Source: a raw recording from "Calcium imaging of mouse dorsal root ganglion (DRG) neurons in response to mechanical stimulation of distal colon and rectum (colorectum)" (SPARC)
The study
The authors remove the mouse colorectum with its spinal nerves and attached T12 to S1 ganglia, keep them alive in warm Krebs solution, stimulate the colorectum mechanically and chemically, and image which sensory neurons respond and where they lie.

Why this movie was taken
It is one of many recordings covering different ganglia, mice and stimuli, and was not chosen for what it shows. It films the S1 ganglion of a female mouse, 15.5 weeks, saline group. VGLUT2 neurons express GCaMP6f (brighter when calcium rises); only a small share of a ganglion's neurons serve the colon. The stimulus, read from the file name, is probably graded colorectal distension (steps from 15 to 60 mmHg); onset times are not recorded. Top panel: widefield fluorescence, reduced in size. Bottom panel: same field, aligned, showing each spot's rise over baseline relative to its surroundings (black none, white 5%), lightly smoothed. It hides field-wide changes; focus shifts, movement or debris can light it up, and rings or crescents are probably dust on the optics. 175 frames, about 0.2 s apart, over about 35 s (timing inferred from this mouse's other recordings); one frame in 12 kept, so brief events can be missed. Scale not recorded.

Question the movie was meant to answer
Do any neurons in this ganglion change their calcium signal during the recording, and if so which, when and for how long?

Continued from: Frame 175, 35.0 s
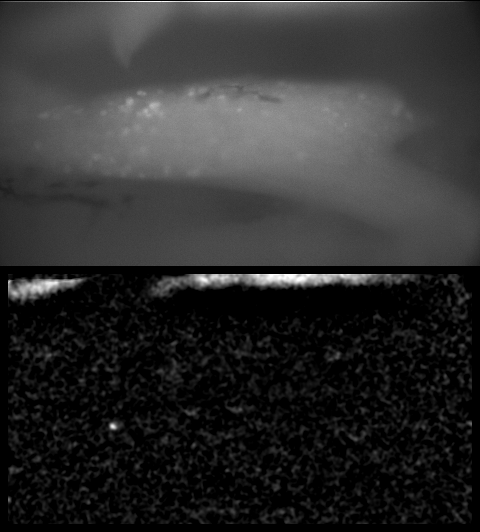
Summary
Sensory neurons in the S1 ganglion send axons to pelvic organs, including the colorectum, and to the spinal cord. When spikes invade the soma, calcium enters and GCaMP6f brightens; when firing stops, pumps clear the calcium and the signal fades. Most neurons in view stayed near rest throughout, as expected if few serve the colon. The whole ganglion was displaced four times, from about 6.4, 12.9, 19.3 and 25.9 s, each time for about 5 s and farther than the last. This probably marks the four distension steps: earlier work on this preparation used 5 s steps of 15, 30, 45 and 60 mmHg (PMC6513768), and the ganglion's other distension recording shows the same shifts, while its mucosal-flow recording does not. Three weakly changing neurons followed the holds: one deep to the dark streaks, one farther from the cluster and one near the tapering cluster-side end. Other neurons fired without following them. One beside the bright cluster fired strongly at 10 to 13.9 s and 23.1 to 27.4 s, and briefly near 0.6, 20 and 30.8 s. One on the cluster-side margin fired briefly near 5.2, 8.2 and 27.6 s. One deeper in, toward the opposite margin, fired from about 29.4 s to the end. A cell on the opposite margin was probably active until about 6 s and again around 16 s.

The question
Yes. Three neurons very probably changed their calcium signal: the cell beside the cluster (two strong responses of about 4 s, three small ones of about 1 s), the cell on the cluster-side margin (three bursts of 1 to 1.5 s) and the deeper cell (over 5 s, no offset seen). Their signals are compact, fixed in the tissue and independent of the dust marks. Three more probably followed all four holds. They rose and fell 0.2 to 1 s behind the dust, as calcium would and movement would not, and they did so again in the other distension recording. They are the best candidates for colonic afferents, of a low-threshold kind if the first step was 15 mmHg. Because they change with each displacement, some contribution from movement cannot be excluded, and pressure itself was not recorded.

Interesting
1. The three step-following cells differ. The tapering-end cell grew with each step, whereas the one by the dark streaks failed about 2 s into the fourth although the ganglion stayed displaced. That could be adaptation or spike failure at high pressure; I am moderately sure, since it failed in the fourth step of the other distension recording too. Recorded pressure, steps in shuffled order and retrograde tracing from the colon would test it.

2. The strongest cells do not simply follow distension. The deeper cell outlasted the last step, the cluster-side margin cell fired before the first, and the repeated responder skipped the second. All three also fire in the mucosal-flow recording. The repeated responder's strong bursts did begin 3.5 to 4 s into a hold and wane near its release, so late recruitment or a gut contraction remains possible. A long recording without stimulation, then blocking the nerve between gut and ganglion, would show which activity is spontaneous.

3. The brightest somata showed no convincing response, and the active cells did not stand out at rest. Bright cells may express more indicator, rest at higher calcium or serve other targets. I am moderately sure of the pattern. High potassium, followed by calcium calibration, would show whether they can respond.

